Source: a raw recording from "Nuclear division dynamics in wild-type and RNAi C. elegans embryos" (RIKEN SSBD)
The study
A collection of 3D time-lapse DIC recordings of early C. elegans embryos, either wild type or with one gene silenced by RNAi, made to measure nuclear division dynamics.

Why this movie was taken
It is one of several wild-type (N2) recordings in the collection; no gene is silenced. It was not chosen for what it shows and may be uneventful. Imaging is label-free DIC, so there are no fluorescent markers and contrast comes from optical differences within the embryo. The six panels (three across, two down, in reading order) are six focal planes of the same embryo, 3.5 µm apart, so a nucleus can pass from one panel to the next, and the same object should not be counted twice. Scale 0.158 µm per pixel. 178 frames, 40 s apart, from 0 to 118.0 min of recording; time since fertilisation is not recorded. Anterior is not marked. Each frame was shrunk and divided by its median brightness, so overall brightness changes between frames cannot be interpreted. 20 frames are missing from this copy and appear black; these are gaps in the record, not events. No clock is printed in the frames shown.

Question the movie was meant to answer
When and where do nuclei divide in an untreated early embryo, and how do their number, size and position change over the recording?

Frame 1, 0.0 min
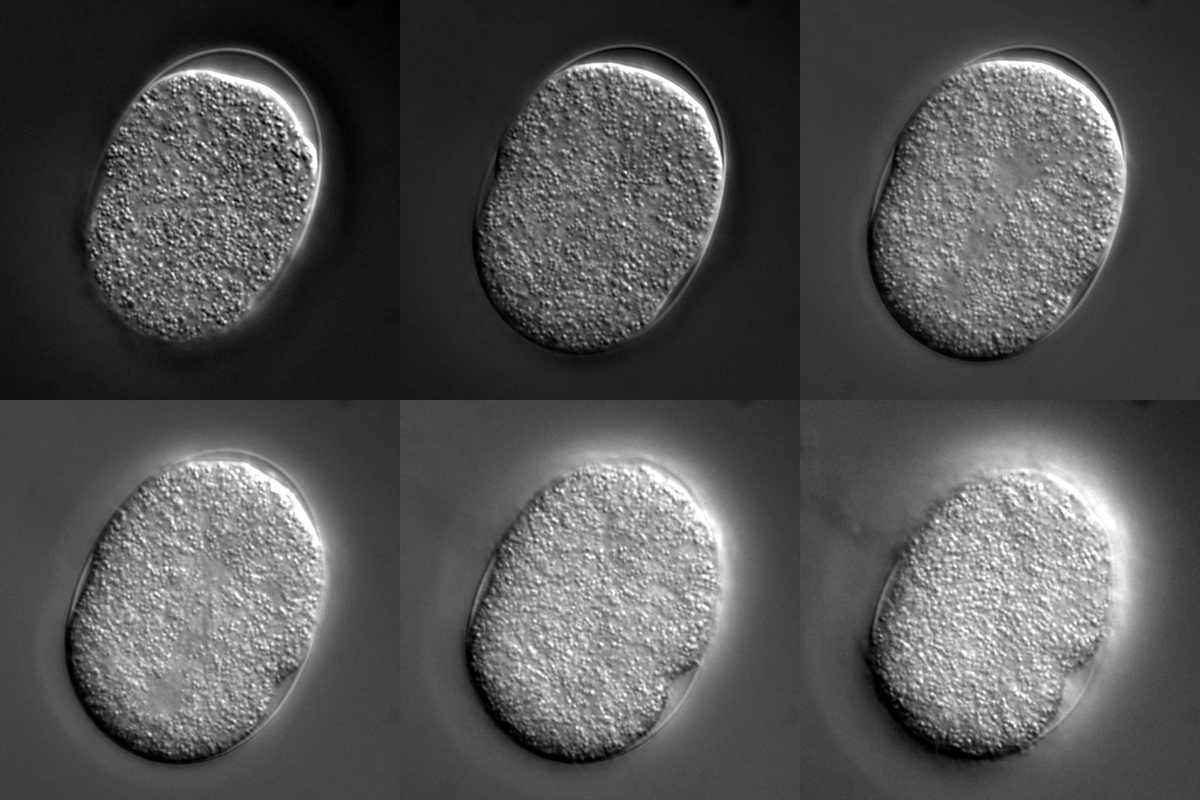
This is a single untreated *C. elegans* embryo inside its eggshell, apparently still one cell and already in its first mitosis. The cytoplasm is packed with yolk granules and other organelles that give the strong DIC texture. Nuclei and the microtubule-rich centres of spindle asters exclude these granules, so they look smooth. In known wild-type development, the maternal and paternal pronuclei meet, a spindle forms along the long axis, and PAR polarity biases cortical pulling so that the zygote divides into a larger anterior AB and a smaller posterior P1. Later divisions are quick and asynchronous. With no gene silenced, this recording provides a baseline for when and where nuclei divide and how their size changes.

No round, smooth nucleus is visible in any plane. Instead, the middle planes show two ill-defined granule-poor areas joined by a faint streak roughly along the long axis, as expected for two spindle poles after nuclear envelope breakdown. The deeper planes show a notch in one flank, roughly level with the spindle's middle. This is probably a cleavage furrow starting on one side, which would mean anaphase or later, but a persistent cortical indentation or a polar body nearby could look similar. The spindle seems slightly nearer the lower end, hinting that this end is posterior; unequal daughters would support that.

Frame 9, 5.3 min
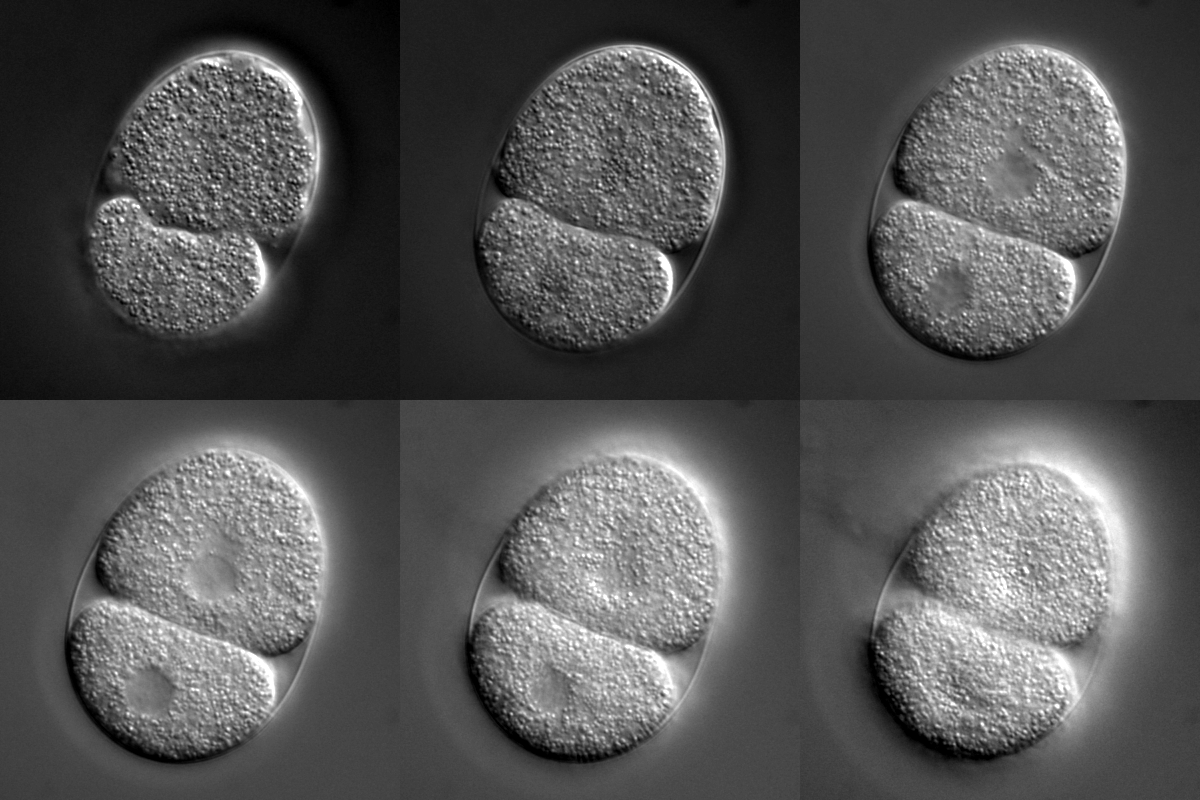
The zygote finishes its first cleavage, and both daughters exit mitosis and rebuild nuclei. The notch was a real furrow: by 0.7 min indentations face each other across the embryo, the notched side much deeper, and by 2.0 min a boundary crosses every plane. An actomyosin ring, known to be positioned by the spindle and often to close off-centre, probably drives this fast ingression. The lower cell is clearly smaller, supporting AB above, P1 below and the lower end as posterior.

From about 2.7 min each cell has a small, smooth, granule-free nucleus, which becomes larger and rounder by 5.3 min, probably because the re-formed envelope imports proteins while the chromatin decondenses. Each nucleus spans neighbouring planes, so there are just two. P1's nucleus moves away from the new boundary, probably carried by its centrosomes and microtubules. The boundary stays curved and reshapes as the cells settle against each other. Both cells are in interphase or early prophase, with no second division yet.

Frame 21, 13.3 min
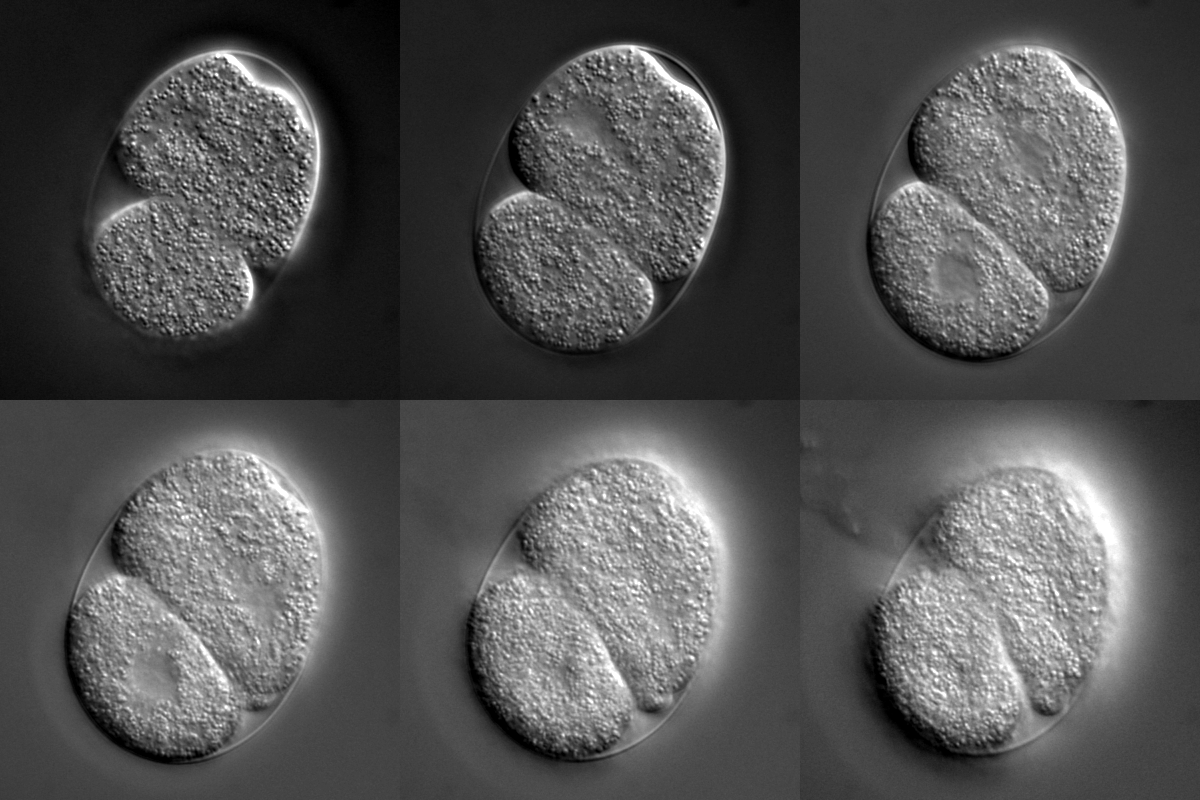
AB enters mitosis first and is now dividing, while P1 lags. Both nuclei swell until about 10.7 min, consistent with continued import and S phase/prophase preparation. AB also rounds up and bulges into P1, probably as its cortex stiffens. By 12.0 min AB's large, smooth nucleus has shrunk to an ill-defined granule-poor patch, indicating nuclear envelope breakdown, whereas P1's nucleus stays distinct and shifts toward the middle of its cell.

Within the next 1.3 min AB elongates abruptly and slides along P1, tilting their boundary. Its granule-poor areas now lie apart, at different depths, as expected for the poles of an anaphase spindle tilted through the planes. The indentation on AB's anterior flank is probably its furrow starting; no boundary crosses AB yet. AB's spindle is known to set up transversely and skew as it elongates in the tight shell.

P1's nucleus is now less regular, suggesting late prophase. In other work, this lag reflects PAR-dependent enrichment of mitotic activators such as PLK-1 in AB, plus a stronger replication checkpoint in P1.

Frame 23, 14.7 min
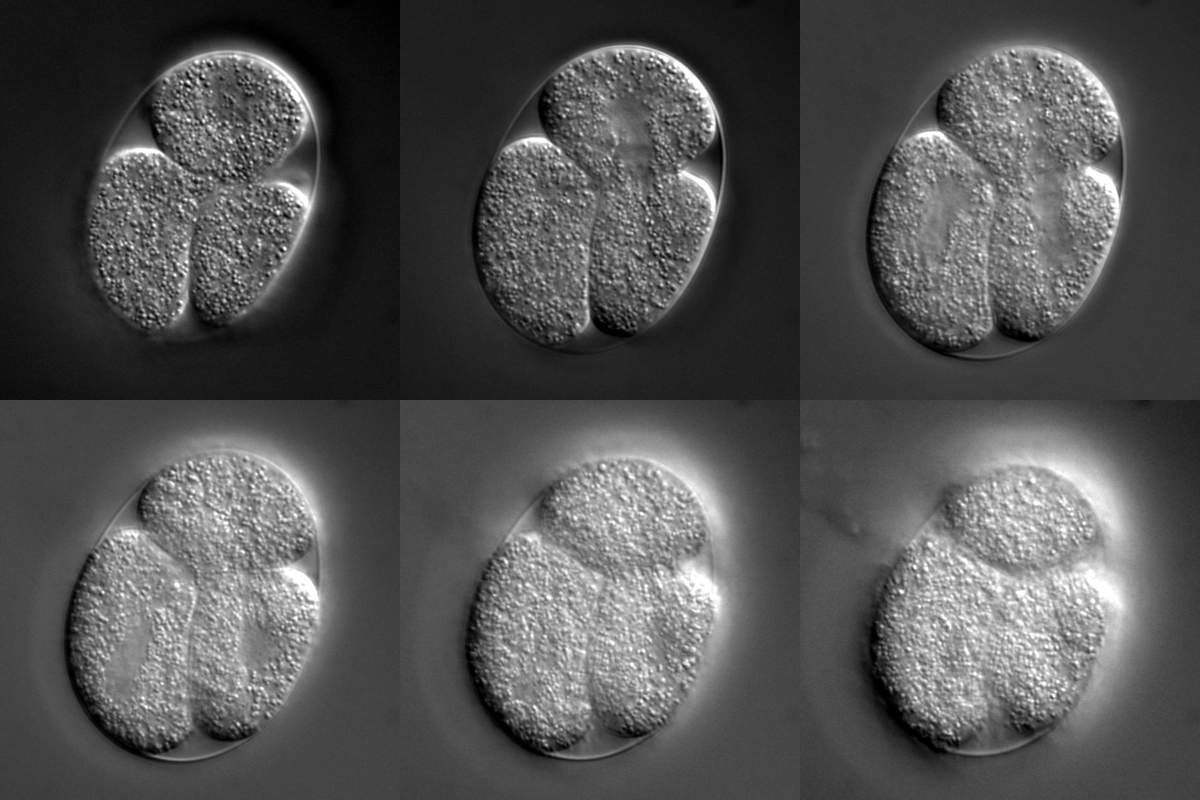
AB is now well into cytokinesis, and its skewing spindle has begun to break the embryo's simple two-ended symmetry. One daughter, ABa, occupies the anterior end. The other, ABp, lies posteriorly alongside P1, and in known development the ABp side becomes dorsal. The flank furrow now sits farther back, probably because the dividing AB rotated within the shell and carried it along. A boundary separates ABa from ABp in the deepest plane, but their cytoplasm still looks continuous in the middle planes, so the ring has probably not closed everywhere. Smooth, granule-poor areas lie in each daughter, with a faint streak between them, as expected for aster centres and a spindle midzone in late anaphase or telophase.

P1 has elongated against ABp. Its nucleus has given way to a long, ill-defined clear zone along the cell's length, suggesting envelope breakdown and spindle assembly on that axis. P1 shows no furrow, so it still lags AB by a few minutes.

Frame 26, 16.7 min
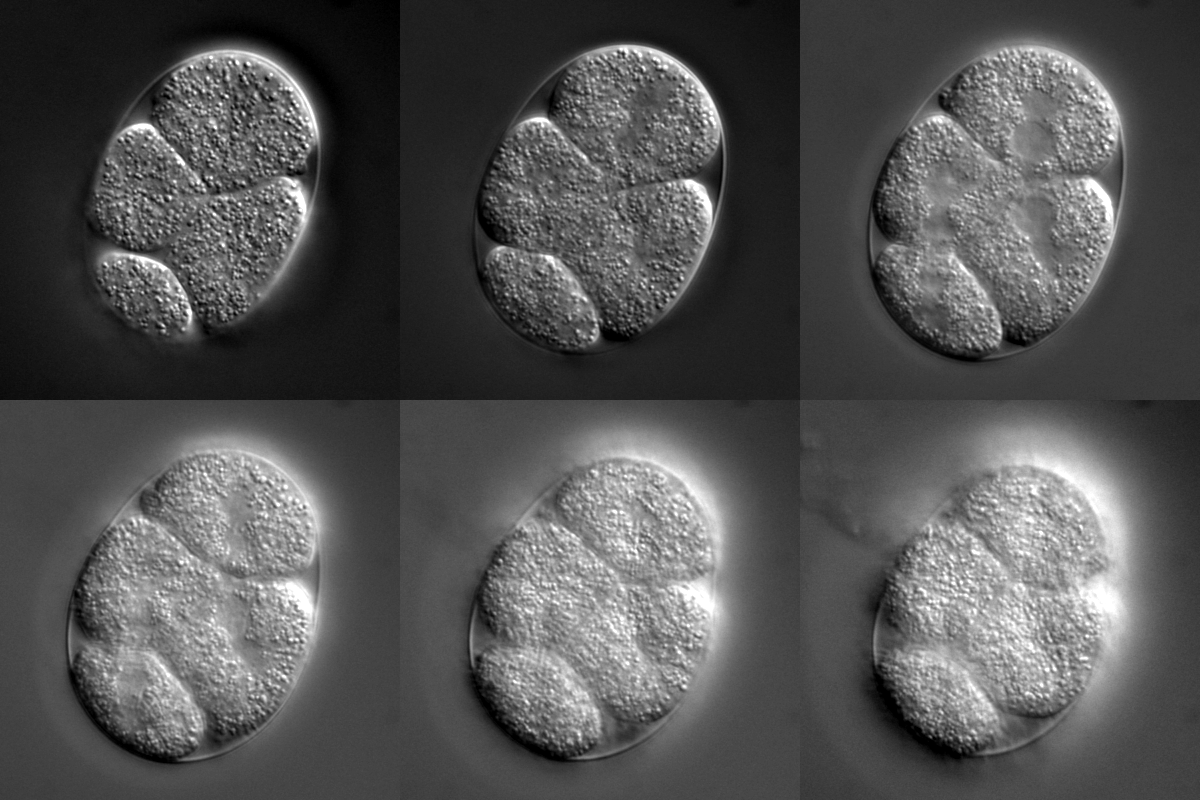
P1 now divides, completing the four-cell arrangement while AB's daughters leave mitosis. ABa and ABp are separated by a boundary through the middle planes by 15.3 min, so AB's ring has largely closed. By 16.7 min each has a small, smooth nucleus near that new boundary, as expected when the envelope re-forms in telophase and begins importing protein.

P1 first bends against ABp, then indents on its outer flank in the deeper planes at 16.0 min; 40 s later the furrow cuts in at every plane. AB's furrow was first seen at 13.3 min, so P1 lags by roughly 2–3 min. The posterior daughter, P2, is visibly smaller than EMS, consistent with PAR-dependent displacement of P1's spindle. Granule-poor areas in EMS and P2 still approach each other across the furrow, so abscission is probably unfinished.

The EMS–ABp boundary is hard to trace, probably because these cells press together along a tilted contact rather than being fused.

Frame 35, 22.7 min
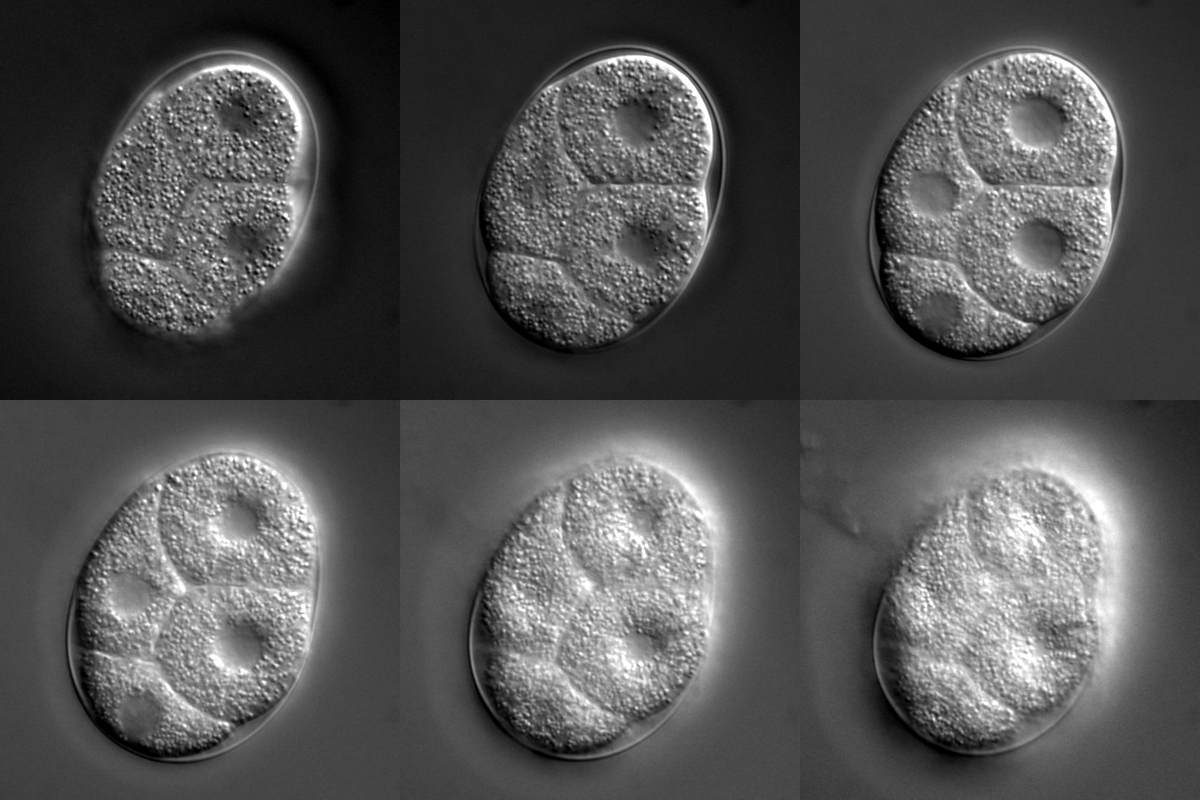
All four cells are now in interphase or early prophase, rebuilding nuclei and pressing together into a compact rhomboid. ABa and ABp nuclei swell steadily and move away from their shared boundary toward their cell centres, probably carried by centrosomes and microtubules. EMS and P2 nuclei become distinct from about 18.7–20 min, trailing the AB pair as their later division predicts. They are still smaller at 22.7 min, with P2's fainter; less time for import and smaller cells could both contribute. No nuclear envelope has broken down and no new furrow appears.

P2 starts rounded behind deep clefts, then flattens against EMS and ABp, while EMS spreads forward along ABa. Relaxing post-mitotic cortices and cadherin adhesion probably widen these contacts. The ABp–EMS boundary is now clear, supporting separate cells. P2 touches ABp and EMS but not ABa; in other work, this arrangement lets P2 send Notch signals to ABp and Wnt signals to EMS, although this movie cannot show signalling.

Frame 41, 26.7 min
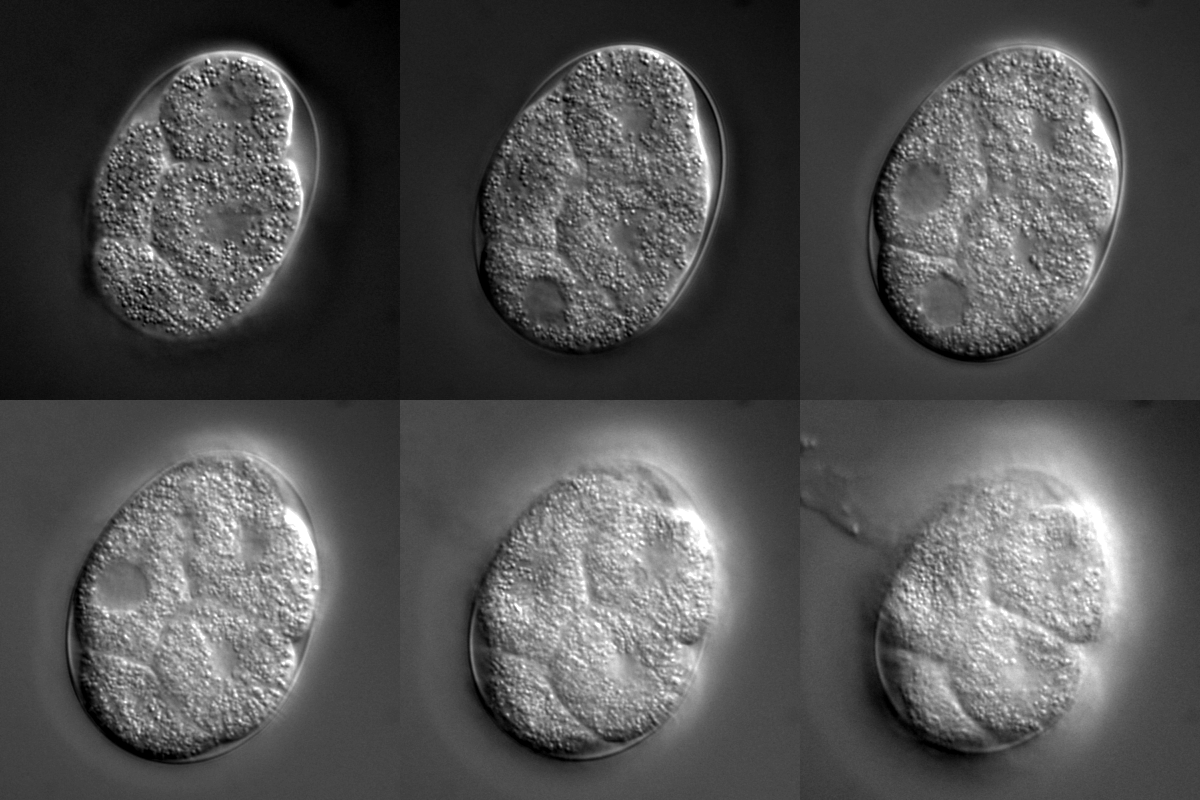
ABa and ABp have entered mitosis almost together and are now elongating through the planes, while EMS and P2 lag. Between about 24.7 and 26.0 min the round AB-daughter nuclei fade into irregular granule-poor patches, indicating envelope breakdown roughly 12 min after AB's furrow first appeared. EMS and P2 keep single, well-defined nuclei, now larger than at 22.7 min.

The big movement comes in the last 40 s. Granule-poor patches lie well anterior in the first plane but farther back in the sixth, in both ABa and ABp, and the ABa–ABp boundary blurs in the middle planes, as expected if it has tilted. These patches are probably anaphase spindle poles; no furrow clearly divides either cell yet.

In other work, these transverse spindles skew with fixed handedness, driven by chiral actomyosin flows, placing left daughters anteriorly. If so, the first plane is nearer the embryo's left; this is the first visible break in left–right symmetry.

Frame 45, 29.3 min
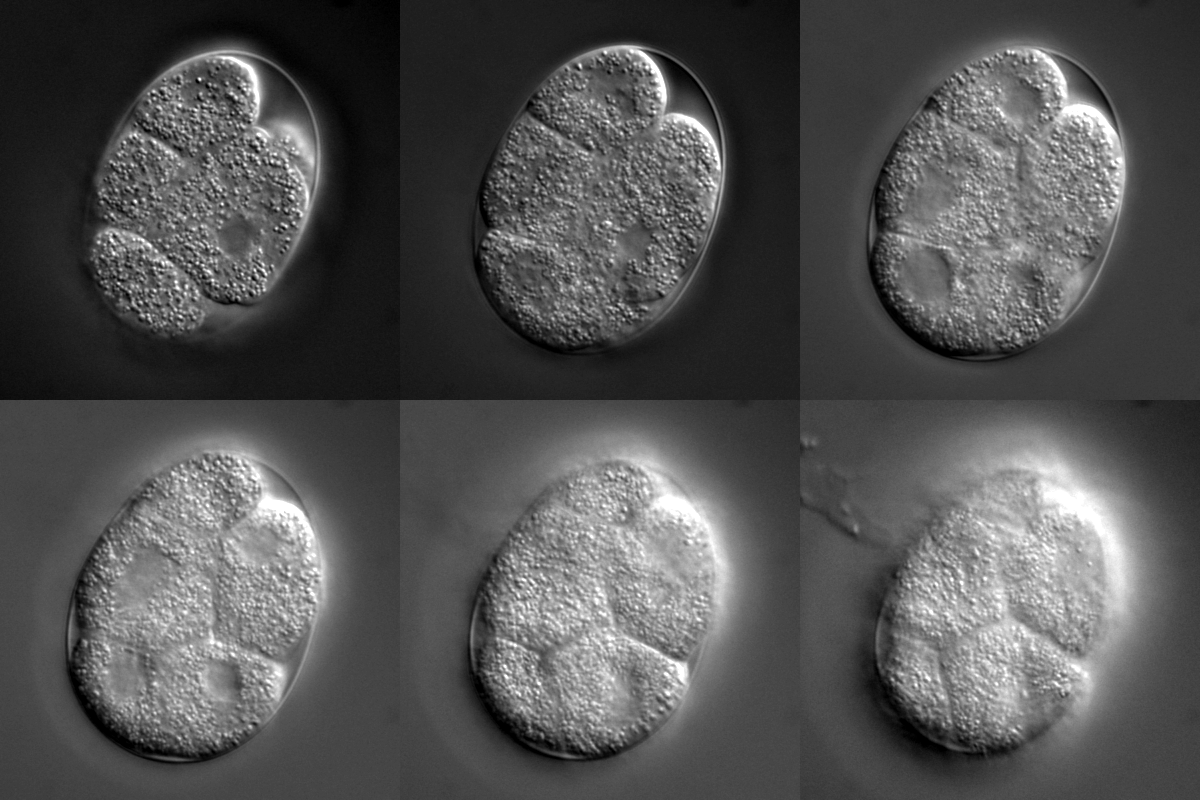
ABa and ABp complete cytokinesis nearly together, taking the embryo to six cells. Their furrows deepen from 27.3 min, and by 28.0 min a deep cleft separates ABa's anterior daughter from its more posterior sister. From about 28.7 min the four AB granddaughters show small, smooth nuclei, ABar's being the faintest, so envelopes are re-forming and importing protein in telophase.

The skew is now built into the cell arrangement. ABal sits at the anterior tip with ABar behind it, while ABpl occupies the first planes and ABpr the deeper ones. This supports the earlier anaphase reading, with left daughters nearer the first plane if handedness is normal. The clefts probably reflect stiff, rounded cortices just after division.

EMS enters mitosis next. Its nucleus is crisp at 27.3 min but by 29.3 min has become an ill-defined, elongated granule-poor patch, indicating envelope breakdown about 3 min after the AB pair. It shows no furrow. P2 still keeps a recognisable nucleus, continuing the order AB daughters, EMS, then P2.

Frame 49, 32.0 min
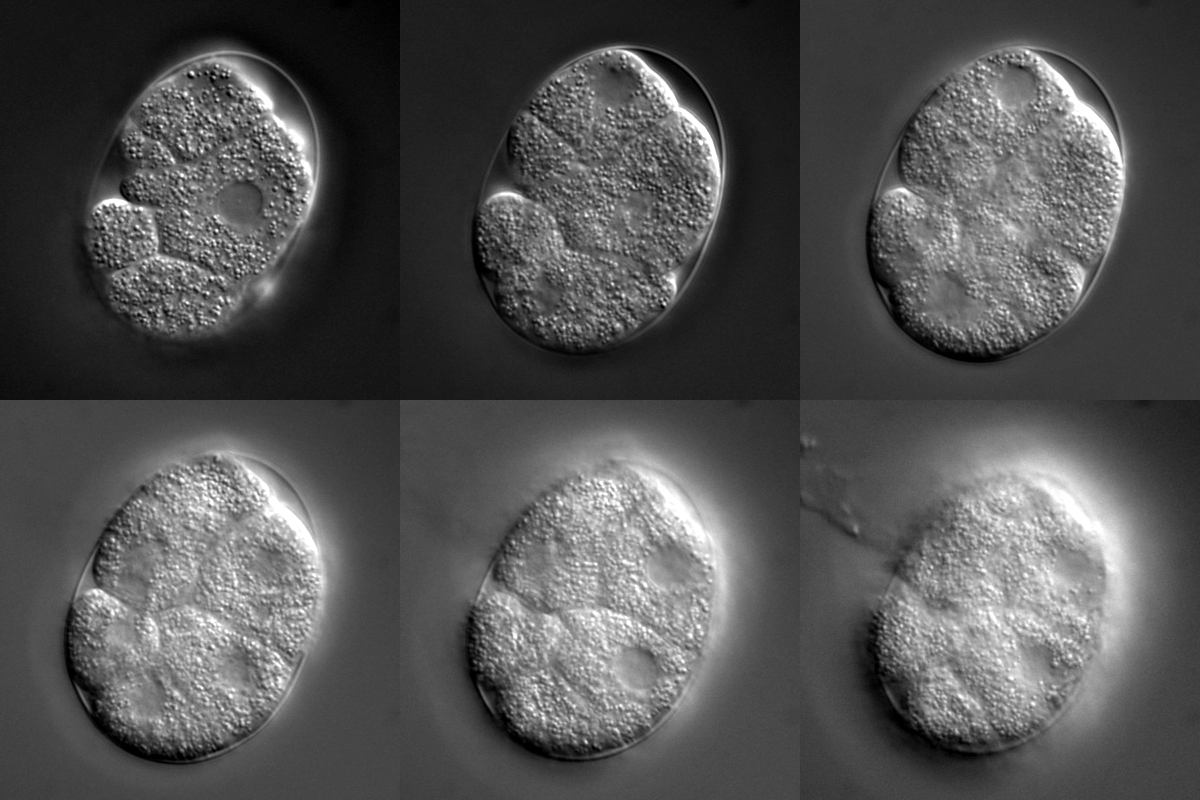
EMS has divided, taking the embryo to seven cells, while P2 remains undivided. The cleavage falls between 29.3 and 30.7 min, about 3 min after the AB daughters' furrows. By 30.7 min a rounded posterior daughter, E, stands out on the flank opposite ABpl, next to P2, and a deep cleft separates it from MS in front. The two sisters lie along the anterior–posterior axis. In other work, Wnt and Src signals from P2 orient this spindle and give its neighbour E gut-founder fate; the contact fits, but signalling is not visible.

By 32.0 min MS has a faint re-forming nucleus in the deeper planes, while E's is harder to define. The AB granddaughters' nuclei are larger and rounder, most clearly in ABpl, and ABal's cleft shallows, probably as import continues and post-mitotic cortices relax. P2's nucleus is distinct through 31.3 min but now has a softer edge: possibly late prophase, though a slight shift in depth could look similar.

